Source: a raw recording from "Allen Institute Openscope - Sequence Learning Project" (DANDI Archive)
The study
Head-fixed mice passively watch three 2 s greyscale natural movie clips (A, B, C) while a multi-plane two-photon microscope images four visual cortical areas at two depths each. Random-order sessions come before and after training sessions in which A-B-C repeats for 50 min. The study asks whether cortical neurons come to predict a learned sequence, and whether this is common to several areas.

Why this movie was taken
It is one excerpt of many recordings, not chosen for what it shows. It is from a training session with 3 earlier ones on record, about 19 min in, repeats 191-201 of 500. Awake female mouse 703102, 142 days old, Cux2-CreERT2;Camk2a-tTA;Ai93(TITL-GCaMP6f); anteromedial visual cortex (AM), 169 µm deep. GCaMP6f in upper-layer excitatory neurons brightens when a cell fires. Left: fluorescence, fixed contrast. Right: same field as dF/F against each pixel's median in the clip, 0% black to +64% white; flickering speckle is noise. 142 frames over 59.32 s, about 0.42 s apart, each averaging 4 raw frames; 1.21 µm per pixel. Single plane, motion-corrected by the authors, smoothed. A starts at 0.8 s and every 6 s after; B and C follow at 2 s steps, without gaps. Recorded running speed is 0 cm/s throughout. Steady activity is absorbed into the median baseline; brief events are blurred.

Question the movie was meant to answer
Which cells, if any, change in brightness during the repeated sequence, and does their timing relate to particular clips?

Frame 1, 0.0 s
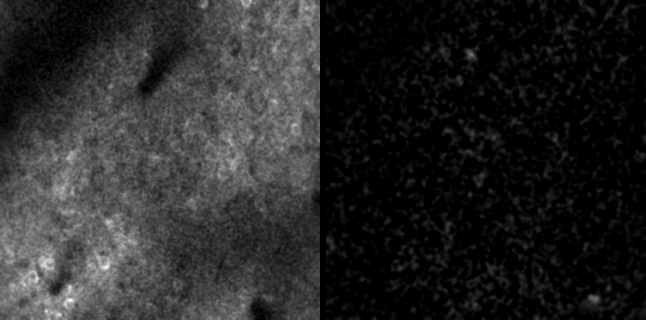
This is layer 2/3 of visual area AM, where excitatory pyramidal neurons sit in a dense felt of dendrites and axons fed by penetrating and surface vessels. Spikes open voltage-gated calcium channels, and GCaMP6f reports the calcium entry, rising within tens to hundreds of milliseconds and decaying over several hundred more, so each frame shows recent firing and not single spikes. The somata look like rings because the indicator stays in the cytoplasm and out of the nucleus; they are clearest beside a vessel in one corner, while much of the glow elsewhere is neuropil. Blood carries no indicator, so vessels appear as dark streaks, and the large dark corner is probably shadowed by a surface vessel.

AM receives visual input from V1 and other areas, along with feedback and state signals. After hundreds of A-B-C repeats, its neurons could respond to clip features, adapt, or anticipate the next clip; timing locked across cycles would separate these from spontaneous firing.

Now, late in clip C with A 0.8 s away, the population is mostly near baseline. Only two compact, soma-sized spots rise weakly above the speckle, probably individual cells with modest or decaying calcium signals. One moment cannot tie them to C. The mouse is stationary, so running is not driving them.

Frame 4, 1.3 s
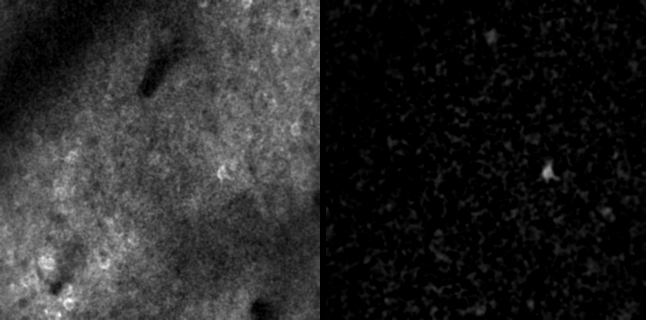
Firing stays sparse and passes between different small sets of pyramidal neurons. The two weak signals from late C have faded by 0.4 s. At that time, still in C, two adjoining somata and another near the vessel rise clearly above the noise; by 0.8 s they are close to baseline. Such short transients fit a few spikes each, since GCaMP6f calcium signals from small bursts decay within about a frame or two here.

At 1.3 s, about half a second into A, a different neuron in mid-field brightens strongly. Its soma is the clearest signal in the field, and the short extensions are probably proximal dendrites or adjacent neuropil. It was quiet at 0.8 s, so the delay leaves room for visual drive from early A to reach AM plus the indicator's rise. Spontaneous firing would look the same once. Recurrence near 7.3 s would support locking to A; the late-C cells would be expected again near 6.4 s.

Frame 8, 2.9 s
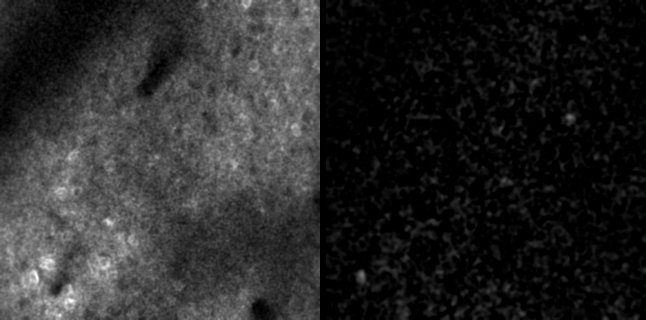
Three pyramidal neurons fire in overlapping succession during clip A, each for a fraction of a second. The mid-field cell keeps firing, its calcium signal peaking at 1.7 s, 0.9 s into A, then collapsing by 2.1 s and reaching baseline by 2.5 s. A second soma, toward the vessel corner, is already up at 1.7 s, peaks at 2.1 s and is gone by 2.9 s; a fainter spot beside it rises with it. A third, ring-shaped soma next to the vessel lights at 2.5 s and is fading at 2.9 s.

The two strongest signals reach the top of the dF/F scale, so they probably reflect bursts rather than one or two spikes. The staggering could mean each cell prefers a different moment of A; direct relay between them is not shown, and chance is possible. B began only 0.1 s ago, too recently to explain the third cell. Locking to A predicts peaks near 7.7, 8.1 and 8.5 s, which refines the earlier 7.3 s estimate based on the first cell's onset.

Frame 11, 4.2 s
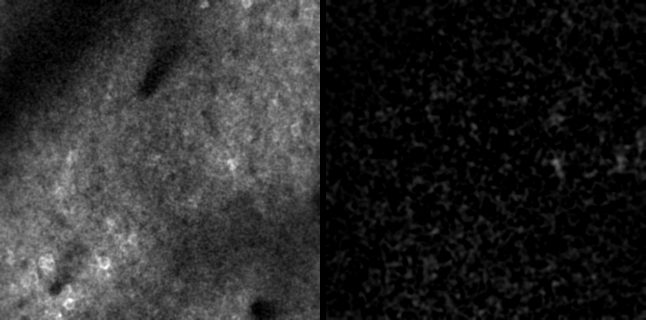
A new set of pyramidal neurons fires during clip B, while the ring-shaped cell left over from late A is quiet by 3.4 s. At 3.4 s, 0.6 s into B, a soma near the field edge jumps from baseline to the top of the dF/F scale. It is mostly decayed by 3.8 s and gone by 4.2 s, as expected if a brief burst stops and calcium is cleared.

Two other cells build up over two frames, both dim at 3.4 s and peaking at 3.8 s, 1.0 s into B: one mid-field, much the stronger, and a ring-shaped soma beside the elongated vessel. Both collapse by 4.2 s. The faint mid-field spot at 2.9 s lies about a soma away, so it is probably a neighbour.

At 4.2 s only weak, partly elongated signals remain, possibly processes or neuropil. The handover from A-active to B-active cells could reflect clip features or chance; locking to B predicts peaks near 9.4 and 9.8 s.

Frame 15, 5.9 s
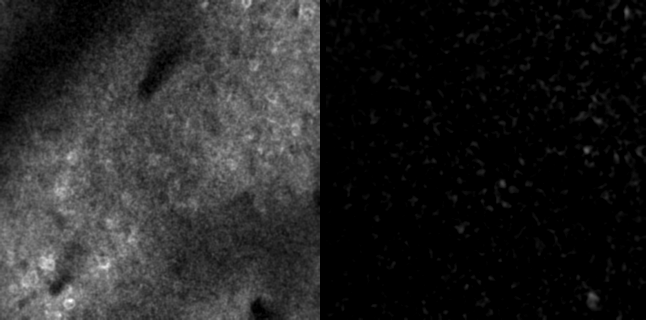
Firing passes from late-B cells to a different neuron around the B-to-C switch. At 4.6 s, 1.8 s into B, a mid-field soma jumps from baseline with a short process attached, probably a proximal dendrite, while another near the field edge also brightens. The edge cell may have begun by 4.2 s, when weak signal lay at its position. It stays strong at 5.0 s, but the mid-field cell has nearly decayed, so the edge cell probably kept spiking longer. Both are quiet by 5.5 s.

A more central soma is up at 5.0 s, only 0.2 s into C, stays bright at 5.5 s and is gone by 5.9 s. Early visual drive, activity from late B or anticipation could each explain its onset. Locking predicts the late-B pair near 10.6 s and this cell at 11.0-11.5 s.

Thin processes near the far corner at 5.5 s may be active dendrites, or neurites shifted into focus. By 5.9 s only dim spots remain, one beside a vessel.

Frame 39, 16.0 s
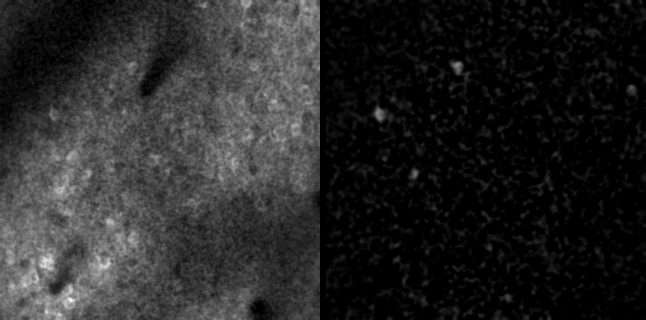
Many of the same pyramidal neurons fire again in the same order over two more cycles, the first good evidence of locking to the sequence. The mid-field early-A cell peaks at 7.6 and 13.5 s, its follower at 8.0 and 13.9 s, and the ring-shaped cell beside the lower vessel at 8.4-8.8 and 14.7 s, around the A-to-B switch. In B, the ring-shaped soma beside the elongated vessel fires at 9.7 and 15.6 s, and the late-B mid-field cell at 10.5 s. Each falls within about a frame of its first-cycle phase, so recurring image features are the simplest cause, though a learned timing signal would look the same in a fixed order.

Size is less constant than timing. The B edge cell is barely detectable at 9.3 s but saturates at 15.6 s, when the mid-field B cell is weak. A soma near the large vessel shadow joins at 10.1 s and, more weakly, at 16.0 s, 1.3 and 1.2 s into B. Another saturates at 14.3 s, late in A, for the first time.

C recruits fewer cells. Mid-C is quiet at 11.8 s, then two somata fire at 12.2 s, 1.4 s into C, one with a thin process, probably a dendrite. Both also rose weakly at 0.4 s, in late C.

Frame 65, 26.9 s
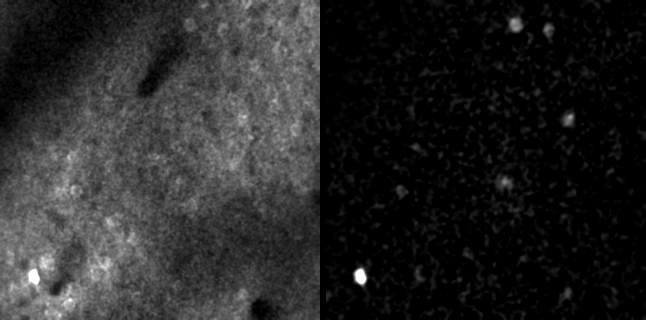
The A-to-B relay repeats through a fourth cycle and into a fifth, so its order looks like a stable property of these pyramidal neurons. The mid-field A cell peaks at 19.8 and 25.7 s, then its follower saturates at 20.2 and 26.1 s together with the soma first seen at 14.3 s.

The switch group is not one synchronous unit. The cell beside the lower vessel saturates first, at 20.6 and 26.5 s; its start before B rules B out as trigger, leaving late-A features or anticipation. An upper-edge cell and a second mid-field cell peak a frame later, at 21.0 and 26.9 s. Each frame spans 0.4 s, so B itself could drive these two, although the upper-edge cell is already faint at 20.6 s, in a frame that straddles the switch.

The ring-shaped soma beside the elongated vessel fires at 21.9 s, 1.1 s into B, as in every earlier B. The neuron near the large shadow is silent then, so it is less reliable.

C is sparse again, but not empty. A thin process lights at 16.8-17.1 s, probably a dendrite whose soma is mostly out of plane. After strong late-B firing at 22.7 s and near silence at 24.0 s, the C cell of 12.2 s saturates at 24.4 s, 1.6 s into C.

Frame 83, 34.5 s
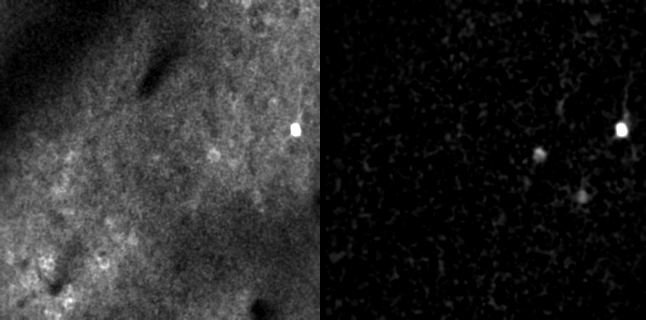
The relay across the A-to-B switch runs again on a sixth cycle and leads into a strong shared response in B. By 32.0 s, 1.2 s into A, the usual mid-A follower saturates with another soma near the edge, while the ring-shaped neighbour climbs until 32.4 s; the mid-field early-A cell skips this cycle. The cell beside the lower vessel is already at 61% dF/F at 32.4 s, before B, saturates at 32.8 s and is decaying at 33.2 s. Its upper-edge and mid-field followers peak at 32.8 s, in the first frame of B, so their faintness at 33.2 s is decay and not failure. That frame reaches 0.4 s into B, late enough for a visual response to B's onset.

At 33.7 s, 0.9 s into B, five somata are active together, including the edge, mid-field and ring-shaped B cells, as expected if one image feature drives several neurons. At 34.5 s the late-B mid-field cell fires with an edge neuron that saturates and lights a thin process, probably a dendrite. This edge neuron also fired at 22.7 s and is not the edge cell of 4.6 s.

The preceding C is silent only early: after a blank field at 29.4 s, one soma fires strongly at 29.9 s and the later-C cell at 30.3 s.

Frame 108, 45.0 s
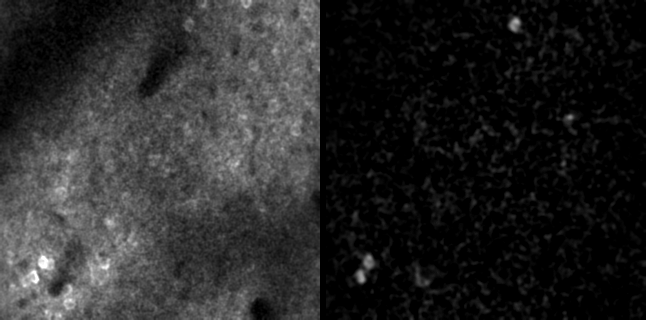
One cycle departs from the usual pattern before the relay recovers. In the A that starts at 36.8 s, the mid-field early-A cell saturates for two frames, 37.4-37.9 s, with dendrites lit, but its follower barely responds, the vessel cell reaches only 26% dF/F at 38.7 s, and the ring-shaped B cell is close to noise at 39.5 s. The second mid-field switch cell is clear at 39.1 s, 0.3 s into B, so this is no general loss of drive; changed arousal, local inhibition or independent cell-to-cell noise could explain it.

A ring-shaped soma below the lower vessel fires repeatedly from 37.9 to about 42 s, through A, B and C, with peaks at 38.3 and 39.5-40.0 s. Such prolonged firing follows no clip and is probably spontaneous or state-driven.

C again recruits a few cells: one saturates at 35.3 s, 0.5 s into C, with nearby processes, and the soma near the vessel that fired at 12.2 s saturates at 42.5 s, 1.7 s into C.

In the next cycle the same early-A cell bursts at 43.8 s, 1.0 s into A, and its follower rises at 44.2 s. The vessel cell saturates at 44.6 s, just before B, and at 45.0 s is fading beside an active adjoining soma, with the upper-edge cell up and the mid-field cell weak.

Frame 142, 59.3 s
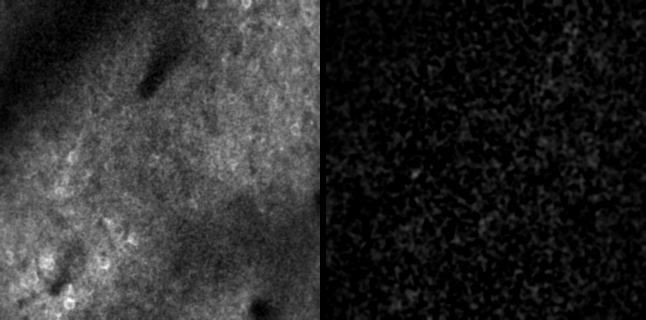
The sequence of pyramidal neurons runs through two more A-B passages with its order intact. In the ninth cycle the early-A cell fires at 49.6 s, its follower at 50.1 s, and the vessel cell saturates at 50.5 s with a process lit among several other active somata. B firing follows by 51.3-51.7 s, and the late-B mid-field and edge cells fire together at 52.6 s, as at 4.6 and 46.7 s. Early C is blank at 53.4 s, then the C cell near the elongated vessel bursts at 54.3 s, 1.5 s into C, matching 12.2, 24.4 and 30.3 s.

In the last cycle the follower saturates at 56.0 s, while the thin process seen at 16.8 s lights again, now in A. At 56.4 s, 1.6 s into A, a neuron near the lower vessel saturates with short dendrites, its only burst in the movie. The regular vessel cell is also up, 0.4 s before B, and peaks at 56.8 s; B cannot trigger it, though late-A drive and anticipation both fit.

The mid-field and ring-shaped B cells are near or at saturation at 57.6 s, 0.8 s into B, and the ring-shaped one is fading at 58.1 s. By 59.3 s, 0.5 s into C, activity is near baseline. Many neurons are therefore sequence-locked, with varying strength; learned prediction is not demonstrated.

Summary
In layer 2/3 of AM, pyramidal neurons combine visual, recurrent and feedback input. Spiking admits calcium, which GCaMP6f reports as soma-wide brightening that mostly fades within one to three frames here. Firing is sparse but ordered: small sets of neurons fire in turn as the clips play, and the same order returns every 6 s. The chain runs from an early-A cell (1.7, 19.8, 43.8 s) to its follower (2.1, 20.2, 56.0 s), a cell beside the lower vessel at the end of A, upper-edge and mid-field cells at B's onset (26.9, 45.0 s), B cells (3.8, 33.7, 57.6 s) and late-B cells (4.6, 34.5, 52.6 s). Activity is highest from mid-A to mid-B and low in C, where a few cells still fire at set times (12.2, 24.4, 54.3 s).

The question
Yes: many neurons change in time with the sequence. Of 81 active sites, about half repeat their timing across cycles more than chance allows, and about a dozen do so very consistently. The same test on a random-order recording from this mouse, folded at 6 s, passes only 3 of 121. The cell beside the lower vessel fires in ten of ten cycles, starting before or just at the switch, about 1.6-1.9 s into A. The ring-shaped B cell fires clearly in nine of ten, 0.7-1.0 s into B, and is weak at 39.5 s. The late-B mid-field cell fires in all ten, though weakly at 16.8 s.

Prediction is not demonstrated. In the random-order recording, made a week later, cells at matching positions keep their clip preference: the late-A cell fires 1.6-1.9 s into seven of eight A clips, none followed by B, and the mid-field switch cell responds within about 0.5 s of B after grey, C or another B. Image features therefore explain the timing most simply. A mouse trained to expect B after A could still anticipate it, so the late-A cell is not fully settled; recordings before any training would test it.

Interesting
First, the late-A neuron keeps its timing while its amplitude varies, with weak signals at 14.7 and 38.7 s against saturation in most cycles. In mouse V1, movie responses are likewise stable in time but unstable in gain across weeks (PMC8397750). Fluctuating arousal or inhibition could scale spike output without changing tuning. I am confident of the variation, less of the cause; pupil size across all 500 repeats would test it.

Second, cells near the A-to-B switch vary independently: at 39.1 s the mid-field cell is clear in a cycle where the vessel cell is at its weakest, and across ten cycles their sizes show no clear correlation. They may follow different moments of the clips, with private noise, rather than form one assembly. Confidence is moderate, because ten cycles are few; noise correlations over all repeats would test it.

Third, the edge neuron at 34.5 s saturates with a thin process lit, probably a dendrite carrying back-propagating spikes, or a dendritic event that amplified the burst. The bright process is clear, its mechanism is a guess. Fast soma-dendrite imaging with sparse labelling could separate these.

